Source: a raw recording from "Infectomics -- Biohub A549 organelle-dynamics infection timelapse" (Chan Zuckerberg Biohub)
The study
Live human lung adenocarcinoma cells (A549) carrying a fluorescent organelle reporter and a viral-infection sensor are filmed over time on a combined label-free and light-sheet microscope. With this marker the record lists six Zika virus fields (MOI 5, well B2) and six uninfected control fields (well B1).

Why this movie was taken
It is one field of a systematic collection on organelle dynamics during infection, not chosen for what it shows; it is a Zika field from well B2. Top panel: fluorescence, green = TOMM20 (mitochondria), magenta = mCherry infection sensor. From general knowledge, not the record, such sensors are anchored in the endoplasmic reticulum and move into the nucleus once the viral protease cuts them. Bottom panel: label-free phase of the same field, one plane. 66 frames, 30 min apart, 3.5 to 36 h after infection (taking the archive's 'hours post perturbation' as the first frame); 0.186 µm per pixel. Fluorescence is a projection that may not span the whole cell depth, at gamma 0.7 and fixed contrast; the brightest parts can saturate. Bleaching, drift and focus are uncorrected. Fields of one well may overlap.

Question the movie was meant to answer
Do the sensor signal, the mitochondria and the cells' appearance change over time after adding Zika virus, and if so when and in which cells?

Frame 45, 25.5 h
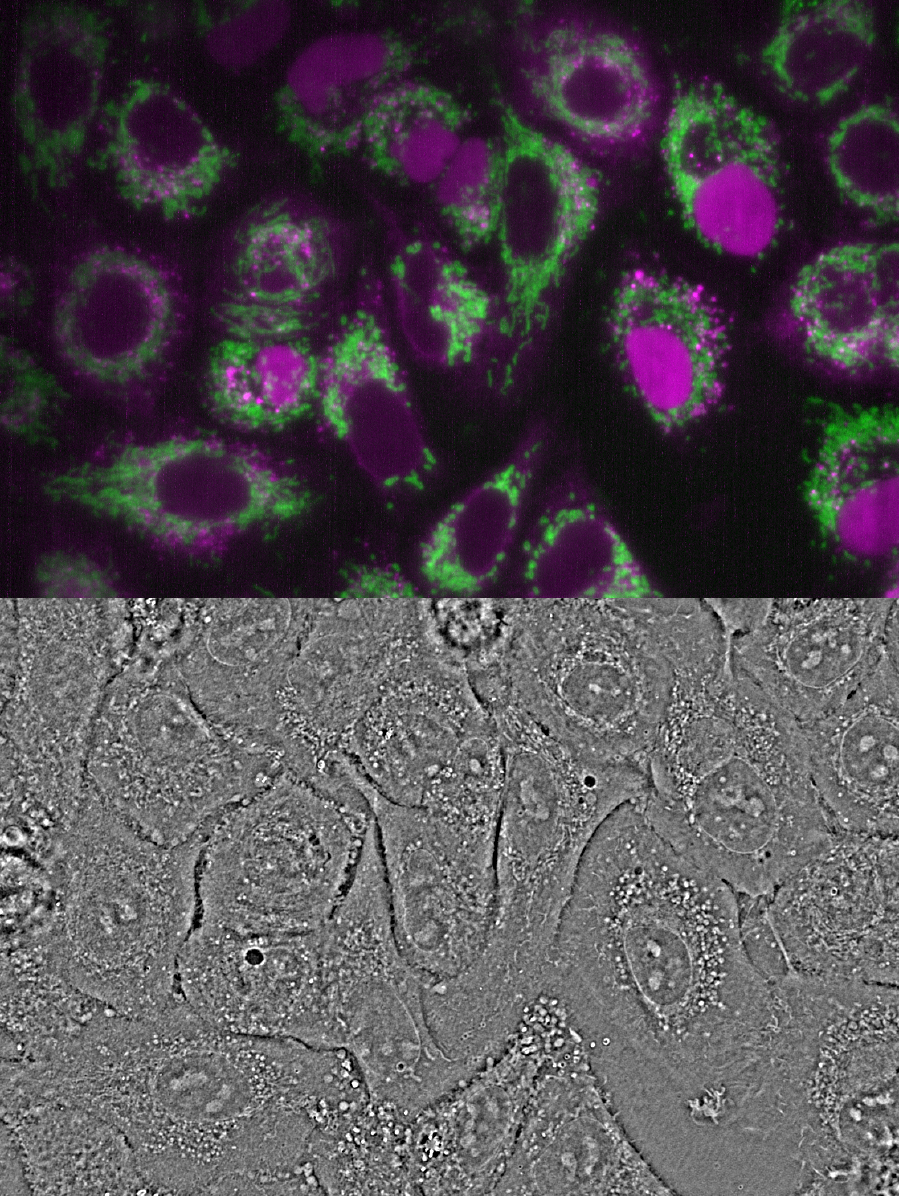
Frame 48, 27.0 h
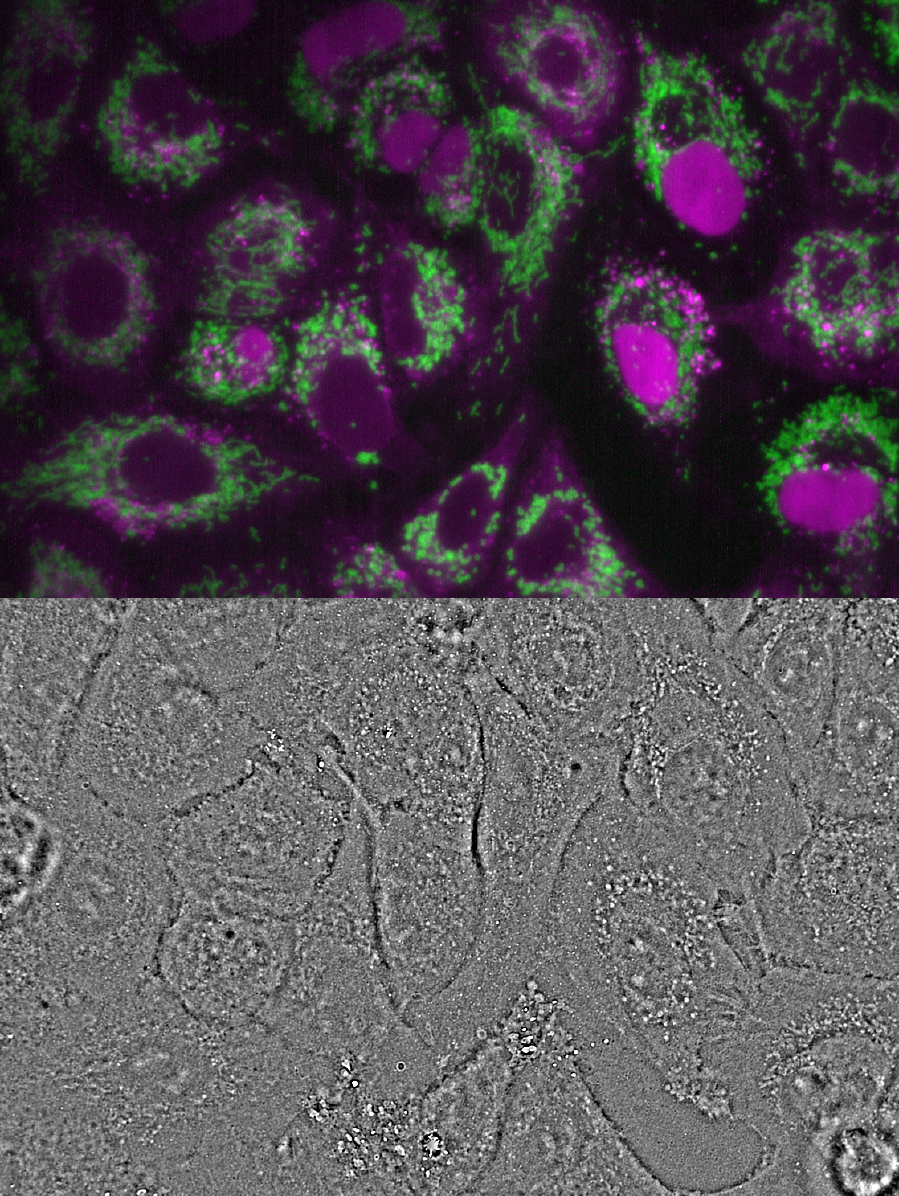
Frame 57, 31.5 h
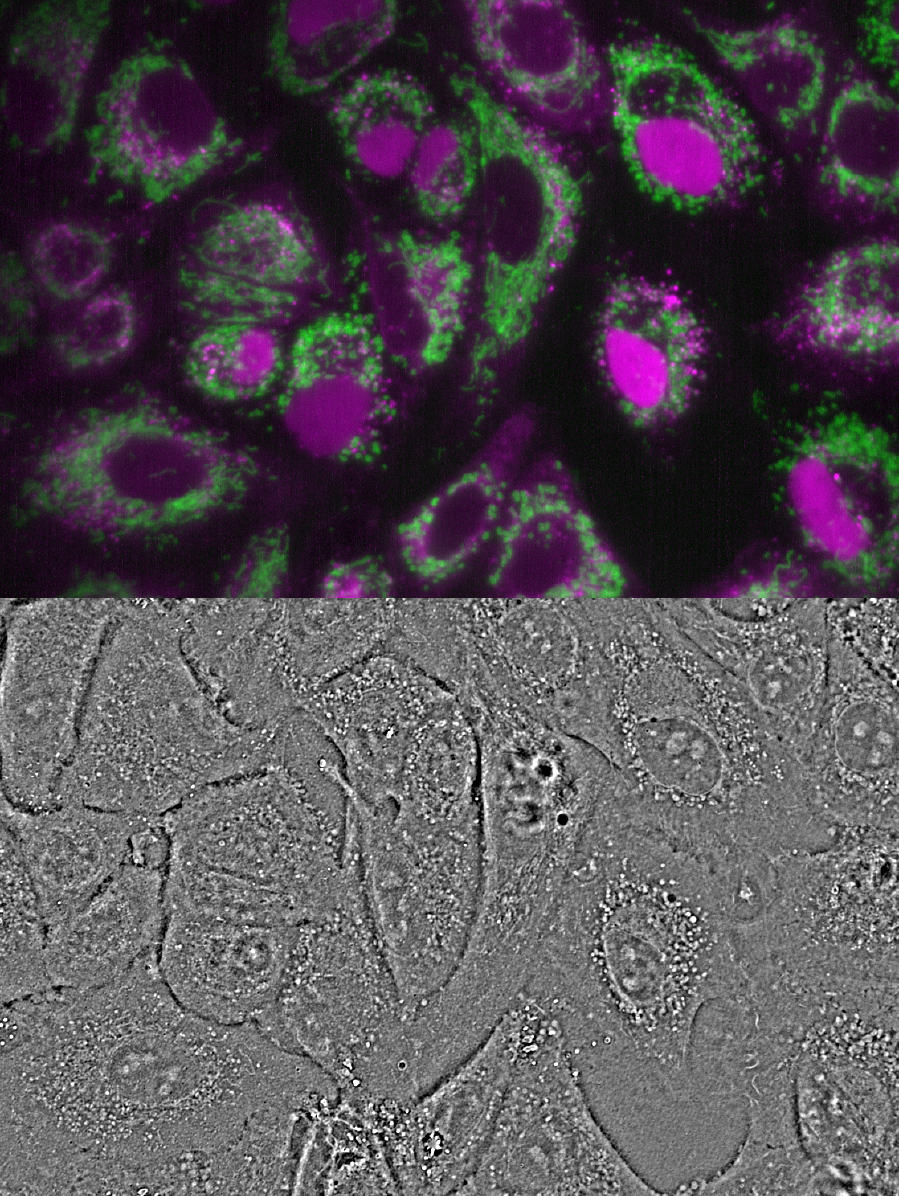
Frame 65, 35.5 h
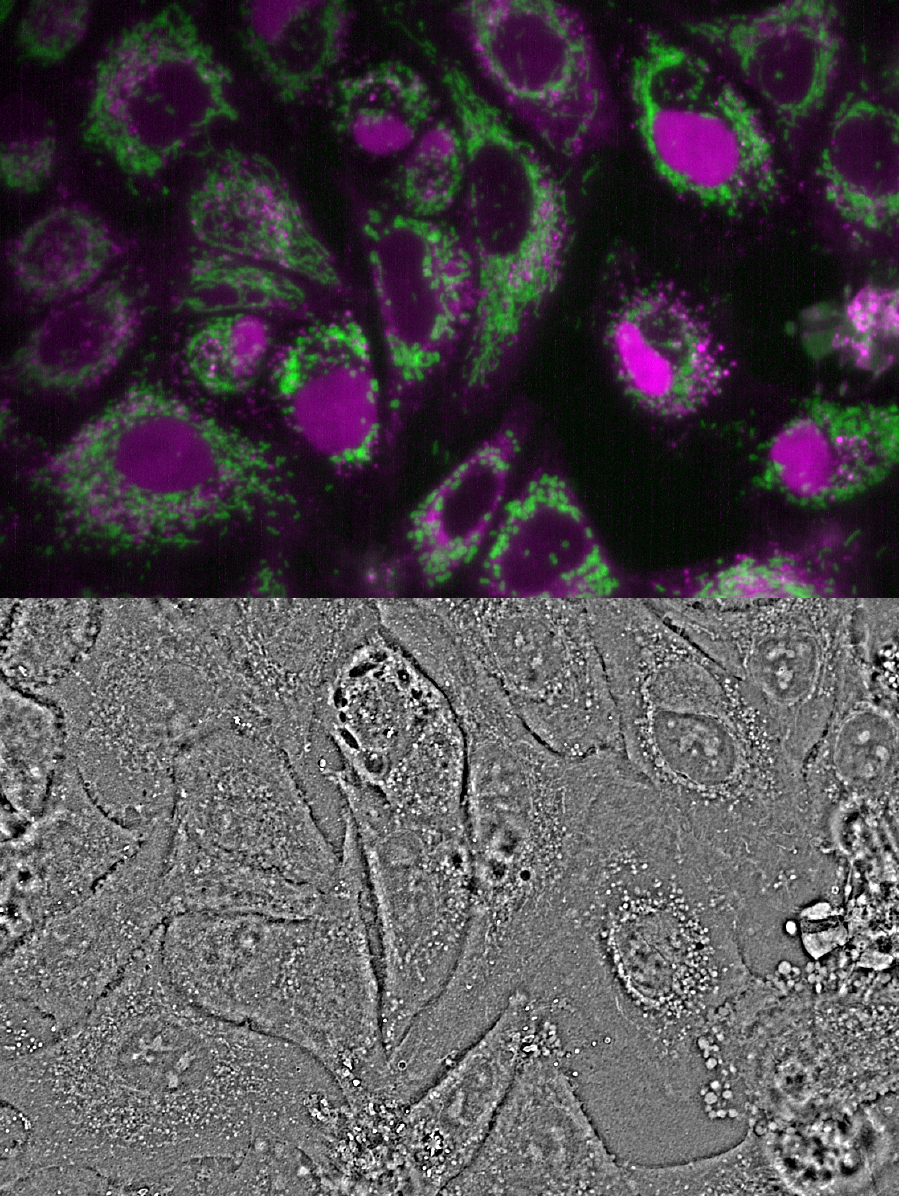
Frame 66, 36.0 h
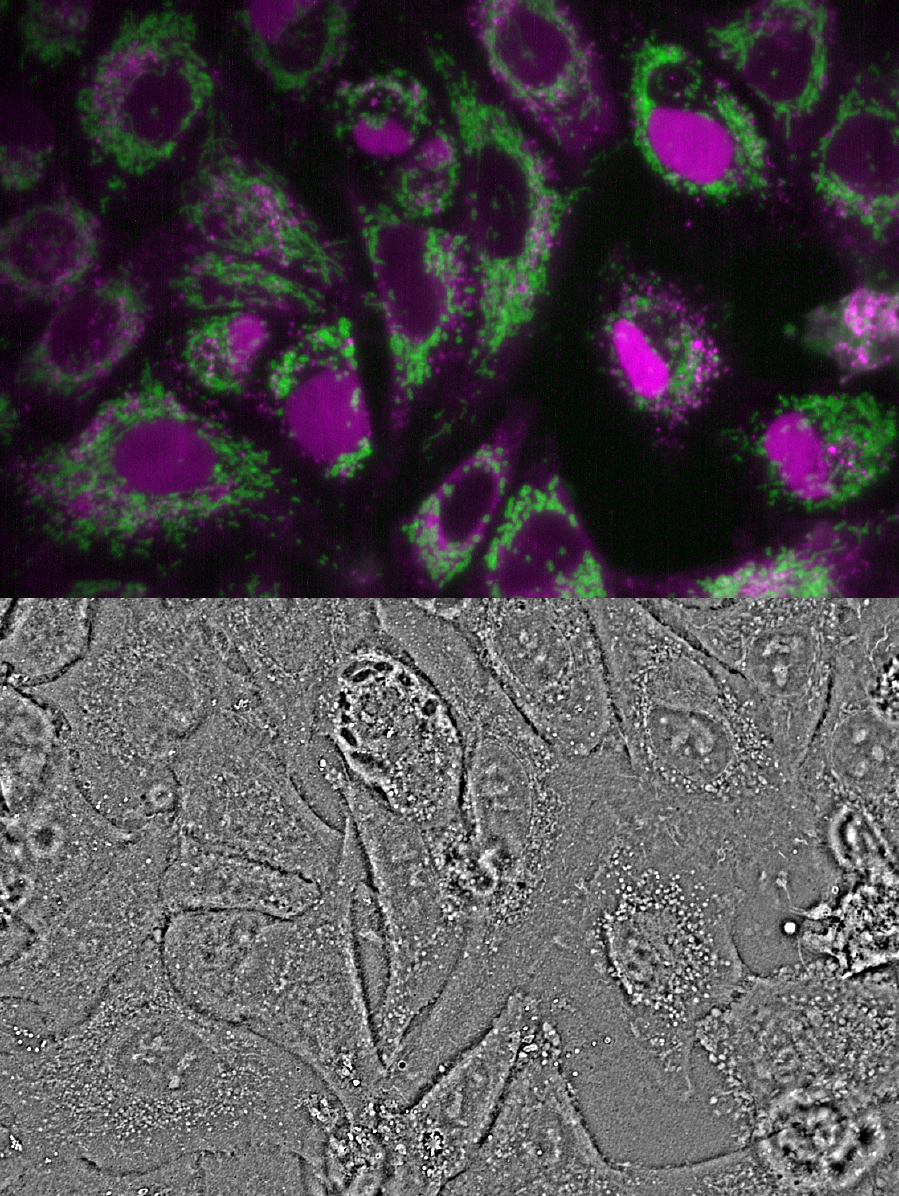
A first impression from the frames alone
A protease-positive nucleus shrinks slowly and becomes wedge-shaped facing a mitochondria-poor pocket, while the cell stays attached. Frames: the nucleus is a full oval until about 28 h. It then narrows over hours, about 150 to 80 µm² by the notes. By 31 to 36 h it is angular, with a flattened side toward a rounded zone ringed by mitochondria. Knowledge: flavivirus replication factories can remodel the cytoskeleton and indent nuclei. Inference: a growing perinuclear compartment may press on the nucleus, or nuclear volume may be lost under stress. The slow tempo differs from the upper-edge cell, whose nucleus collapsed within about 30 min. A long-lived compressed nucleus would be a distinct infection state.

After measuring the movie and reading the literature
Infected nucleus narrows beside a mitochondria-poor pocket
In one Zika-infected lung cell the nucleus slowly lost about 40% of its projected area, mostly on the side facing a rounded mitochondria-poor pocket; slow shrinkage was seen in 8 of 9 sensor-positive nuclei measured, but strong one-sided narrowing beside a pocket only in this one, and there was no usable measurement in uninfected cells.

The tests that would settle the cause could not be run: the movies carry no viral, ER, cytoskeletal or DNA marker and no 3D volume, and my tracker was unreliable on control nuclei. What follows is what is seen.

The first reader saw a Zika-positive nucleus shrink slowly and become wedge-shaped beside a mitochondria-poor pocket. In that one cell this is real. Projected area was near 150 µm² at 19.5-24 h, 137 at 28 h and 79-91 µm² at 35-36 h. The loss is 41-43% at three thresholds. Width fell far more than length, and the half facing the pocket lost 52-56% against 21-23% for the other half. Phase images show the same flattened edge by eye, with nucleoli visible and the cell attached. Saturation is negligible. Projection remains a limit: tilt or thickening of a constant-volume nucleus could narrow its outline and raise its brightness.

I then measured nine sensor-positive nuclei in four fields of the same well. Area fell in eight and rose in one. Four had a clear pocket by eye, but only the focal cell was strongly one-sided; two were weakly so and one, near the frame edge, shrank evenly. Four of the five nuclei without a clear pocket shrank too, and two nuclei lost most on the side away from their mitochondria. Slow shrinkage is therefore common among these cells and does not need a pocket. Whether it also happens without infection is unmeasured; by eye I saw no such case in two control movies.

The literature makes the shape unsurprising. In another human line, most Zika-infected cells by 24 h have a large ER-derived compartment beside a nucleus bent into a bean (PMC8699624). In A549, replication vesicles gather on one side of the nucleus in a vimentin cage (PMC13288479), though there mitochondria condense onto the cluster in West Nile infection, whereas here they ring the pocket. I infer at about 65% that the pocket is this compartment, and at about 50% that it shapes this nucleus. Pressing alone is an unlikely cause of the shrinkage (about 15%), because the organelle-filled cell centre contracted from about 510 to 390-435 µm² (coarse mask) and the far half shrank as well. Pocket growth itself could not be measured.

The source is a raw data record with no paper. What is left as new is a live time course in one cell of a deformation known from fixed cells. It is not evidence for a distinct infection state. A 3D nuclear volume with a DNA dye in infected and uninfected cells, then ER, NS3 and vimentin staining of the same cells, would decide.

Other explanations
1) Late stress or pre-death nuclear shrinkage unrelated to the pocket, about 0.3 as the main cause. For: 8 of 9 positive nuclei lose area, including 4 of 5 without a clear pocket; mCherry density rises; the cell centre contracts. One of the 9 (field_B_2_000001) later collapses with death. Against: focal loss is mainly on one side; nucleoli remain and the cell is attached at 36 h. 2) Tilt or rotation, or thickening as the cell rounds, about 0.2: the projection could give narrowing with rising density and modest length change. Against: flattened edge facing the pocket also visible in a single phase plane, itself not proof of volume. 3) Ordinary shape change in uninfected A549, about 0.1: not seen by eye in 2 control movies, but not measured; several unremarkable positive nuclei also change 16-20%. 4) Threshold, saturation or focus artefact, below 0.03 for the area change: three thresholds, two methods and phase agree.

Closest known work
Nearest: PMC8699624 (opened, passages): in ZIKV-infected SNB19 cells, 79% have a mature viroplasm by 24 h and the nucleus is 'typically distorted into a concave bean-like shape adjacent to the viroplasm'. Same: side, shape, approximate timing. Differs: other cell line, shape from fixed cells, no time course of nuclear area in the passages read. Left as new: only the live time course in one A549 cell. PMC13288479 (opened, passages): ZIKV/WNV replication vesicles cluster on one side of the nucleus in A549, with vimentin cage and delayed death pathways. Differs: mitochondria (shown for WNV) condense and colocalise with the cluster, whereas here they ring a pocket, which is a point against identifying the two; no nuclear shrinkage in passages read. PMC13517270 (opened, passages): NS3 alone builds a compartment-like structure; no nuclear shape found. PMC10766649 (opened, passages): SUN2 in ZIKV replication; no nuclear shape change found. PMC9640912 (opened, passages): live ER-anchored protease reporter; no nuclear shape measurement found. PMC12968617 (not opened, abstract): vimentin cage.

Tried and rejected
Pocket area failed, so pocket growth is untested. Control nuclei: green-hole tracking gave one usable track, 196->233 µm²; the star-convex tracker on 15 control nuclei jumps between outlines (median step 6-31%), so control absence is by eye only. A first multi-movie segmentation returned no output; a coarser one merges cells, so cells were re-measured individually. Measurements against the pressing reading: two nuclei lose most on the side away from the mitochondria (small left cell +5/-32%, field_B_2_002001 -3/-42%), two lose evenly, and one cell without a clear pocket is one-sided (field_B_2_000001, -39/+7%); one nucleus grows. 'Distinct infection state' is not supported. My first report gave the far-half loss as about 13%; at three thresholds it is 21-23%, corrected here. The 9 cells were those trackable to late frames, not a random sample. Two Zika fields and four control fields were not examined.

